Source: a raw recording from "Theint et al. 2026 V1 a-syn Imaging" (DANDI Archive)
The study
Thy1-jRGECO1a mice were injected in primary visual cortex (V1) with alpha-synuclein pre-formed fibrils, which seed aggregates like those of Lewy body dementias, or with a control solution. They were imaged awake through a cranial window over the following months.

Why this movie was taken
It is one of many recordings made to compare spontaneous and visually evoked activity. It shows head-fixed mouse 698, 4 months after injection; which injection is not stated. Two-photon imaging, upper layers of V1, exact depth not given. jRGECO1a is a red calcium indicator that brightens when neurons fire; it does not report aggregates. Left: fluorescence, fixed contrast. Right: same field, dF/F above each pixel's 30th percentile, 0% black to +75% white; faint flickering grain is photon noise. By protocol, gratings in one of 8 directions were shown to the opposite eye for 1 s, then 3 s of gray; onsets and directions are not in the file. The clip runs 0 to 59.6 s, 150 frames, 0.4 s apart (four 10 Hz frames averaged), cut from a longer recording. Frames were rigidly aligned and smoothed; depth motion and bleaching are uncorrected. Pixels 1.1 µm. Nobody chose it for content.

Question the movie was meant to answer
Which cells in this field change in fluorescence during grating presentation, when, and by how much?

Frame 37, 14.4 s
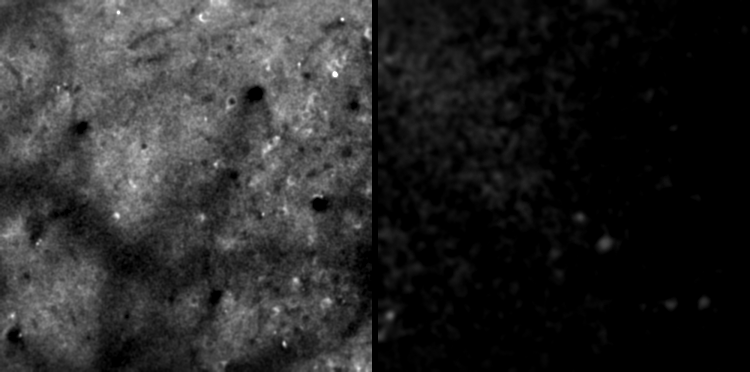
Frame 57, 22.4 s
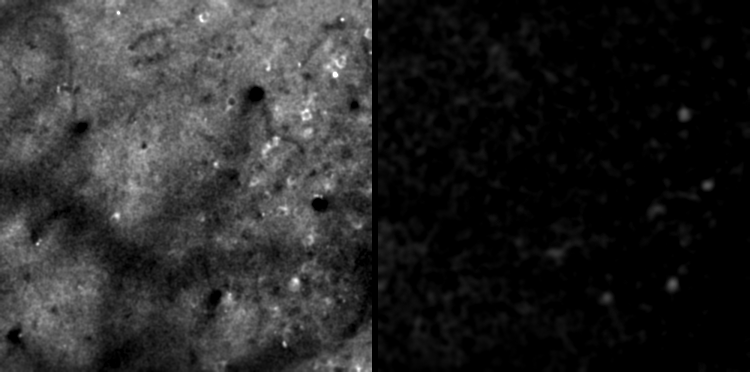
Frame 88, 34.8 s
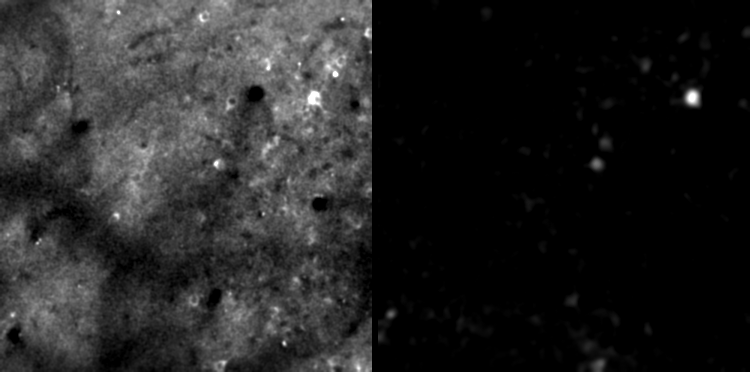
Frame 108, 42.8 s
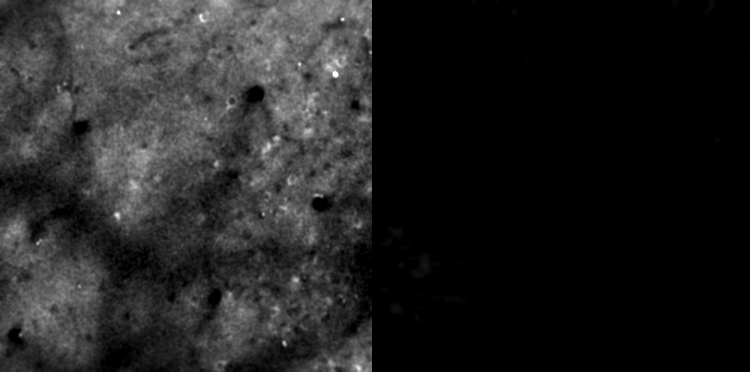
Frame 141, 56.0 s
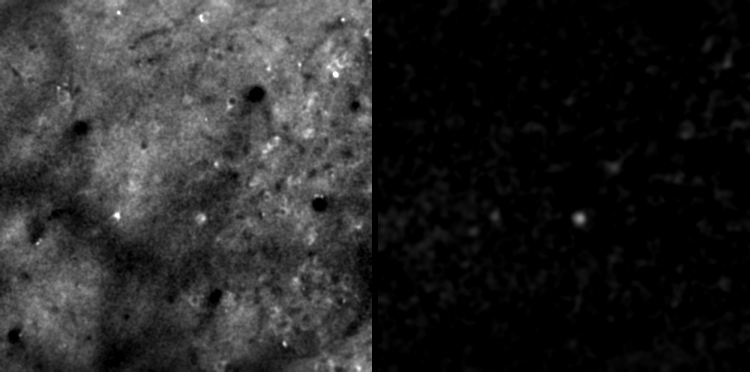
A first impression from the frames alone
The lower cell's responses group into two neighbouring pulses of every four, as an orientation-tuned neuron would under an ordered direction sequence. Seen: counting pulses from 1.6 s (pulse 0) at 4 s spacing, the lower cell is about 50% dF/F or more at pulses 1, 2, 5, 6, 10, 13 and 14 (5.6, 9.6, 21.6, 25.6, 41.6, 53.6, 57.6 s). It is weak or absent at pulses 0, 3, 4, 7, 8, 9 and 11. The main exception is a strong response at pulse 12 (49.6 s). So 7 of 8 pulses at positions 1 and 2 of a 4-pulse group are strong, against 1 of 7 at positions 0 and 3. Established: many V1 neurons respond to both opposite directions of one orientation. Inference: if the 8 directions step in 45 degree order, opposite directions fall 4 pulses (16 s) apart, so one orientation and a neighbouring one would give this pattern. The earlier notes saw only a loose 8-pulse repeat; a 4-pulse grouping explains more of the responses. The grouping was found after looking, so chance is a real alternative.

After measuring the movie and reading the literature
Visual cell's responses may follow a looped stimulus list
One nerve cell in mouse visual cortex fired on some stripe-pattern presentations and not others; response patterns came back every eight presentations (32 s) clearly in clips of two other mice but only marginally in both clips of this mouse, and the proposed four-presentation grouping could not be told from chance.

What cannot be settled comes first. The stimulus log and the rest of the recording are not available, so no grating direction is known, and in this clip the evidence for any repeating order is marginal and depends on method.

The cell itself is real and selective. It brightens by up to 86% or more on some 4-second field pulses and hardly at all on others. The first reader's count holds: 7 of 8 pulses at positions 1 and 2 of each group of four are strong, against 1 of 7 elsewhere. Two of the seven are borderline, and the cell also fires between pulses. Motion is at most 0.3 px, so this is not a motion artefact.

The 4-pulse grouping is not distinguishable from chance once every period, phase and width that could have been picked is counted (p = 0.10-0.15). Across the cells a 16 s lag is not raised at frame level in any of four grating clips. One clip, rec_16236170, shows a nominal lag of four pulses in another test (p 0.008). Neighbouring trials are not more alike, as 45-degree steps would predict.

The reader's earlier, looser idea of an 8-pulse repeat fares better. I compared the field with itself at each lag, after removing the shared brightening. The best lag was 32.0 s, eight trials, in 4 of 4 grating clips and in 0 of 2 spontaneous clips. A stricter test, cutting the clip between pulses and correcting over ten lags, leaves it strong in 2 of 4 (mice 307 and 328, p at most 0.0007) and marginal in the two clips of this mouse (0.048 and 0.042). In those two it fails on unselected tiles, and in the main clip also without common-mode removal. One spontaneous clip leans towards 32 s on tiles (p 0.049 uncorrected). The target resembles itself eight pulses later (0.64 raw, 0.75 subtracted), but that rests on seven pairs and is uncorrected.

I therefore infer a fixed list of eight directions, looped, as about 95% likely in the two other mice and 80% here, where it is partly borrowed from them. The order within the loop is undetermined: a raised lag of three trials appears equally in spontaneous clips. That the mice shared one list is not shown.

Direction-tuned V1 cells in this indicator line are established (PMC6181368). Comparable work uses pseudo-randomised orders, and predictable sequences alter V1 gain, so a loop could confound direction with trial order. That is a design point, perhaps stated in the source preprint, which could not be opened. Folding all 150 s at 32 s, or the log, would settle it. Nothing here bears on alpha-synuclein.

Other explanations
1. Ordered 45-degree steps, opposite directions 16 s apart (first reader's idea), about 15%. For: target R2 0.29 at period 4; rec_16236170 pulse-level lag 4 nominal (p 0.008, 0.04) and circular lag 4 z 1.52. Against: lag-4 p 0.91, 0.18, 0.80, 0.24 in main, 6170, 5878, 5919; main circular lag 4 z -1.96, four-clip Stouffer -0.45, adjacent trials no more alike (-0.62); cells with p < 0.05 at lag 4 are 2 of 127, 6 of 85, 8 of 123 and 11 of 134, near the 5% expected. Strong direction selectivity could hide a lag-4 signal.
2. Fixed loop in some other, non-45-degree order, about 65%. Lags of 12 and 20 s looked raised (circular lag 3 Stouffer z 2.32), but lag 3 is as high in both spontaneous clips (z 2.9 and 2.5 against 2.1, 0.4, 2.4, 2.5 in grating clips), so no particular order is supported.
3. Order random in this recording and the grouping chance, about 18%. For: corrected p 0.10-0.15 in this cell; main-clip repeat method-dependent. Against: the loop in two other mice under the same protocol.
4. A 32 s state or instrument cycle, about 2%. Against: not in rec_16236194 by any of three methods; the tile result in 6211 keeps it open.
5. Motion or neuropil artefact in the target, under 2%.

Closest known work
Nearest: PMC6181368 (opened): Thy1-jRGECO1a mice, V1 neurons tuned among 8 grating directions. Same indicator line, area and kind of response; mice anaesthetised; no order finding in the passages read. Nothing biological is left as new beyond it; only the apparent looped order in this dataset is left, a design feature.
PMC6448874 (opened): 8 directions, tuned V1 cells, pseudo-randomised order unique to each experiment; differs from a fixed loop.
PMC9981605 (opened): random versus rotating grating sequences; predictability changes V1 gain. Shows why order matters; not this loop.
PMC8643497 (opened): awake two-photon imaging after alpha-synuclein fibrils, but somatosensory cortex and whisking.
PMC11499870 (opened): drift of preferred orientation in V1; nothing on a fixed loop in the passages read.
PMC12324519: source preprint, could not be opened.

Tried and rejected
Pulse-level lag correlation: lag 8 supported in main (p 0.021, 0.005), 5878 and 5919, not in 6170 (0.30, 0.39); it also gave lag-8 p 0.008 in spontaneous 6211, so it is too loose alone. Single cells at lag 8 with p < 0.05: 19 of 123 and 24 of 134 in 5878 and 5919, but 10 of 127 in main, 3 of 85 in 6170, and 10 of 84 in spontaneous 6211: single cells are weak evidence in this mouse. Aligning the sequence between clips by recording time: main-5878 matched (r 0.42), main-5919 (-0.06) and 5878-5919 (0.11) did not, and 6170 had another pulse phase, so a common list across mice is not shown. A lag-3/lag-5 spacing of related directions was dropped because spontaneous clips show lag 3 equally.
Could processing make it? Frame averaging, alignment and smoothing act over 0.4 s or a few pixels and contain no 32 s period (inference). But the 60 s excerpt leaves only 6-7 repeat pairs, ROI choice and common-mode removal matter in mouse 698, and display clipping hides the target's true peak sizes.

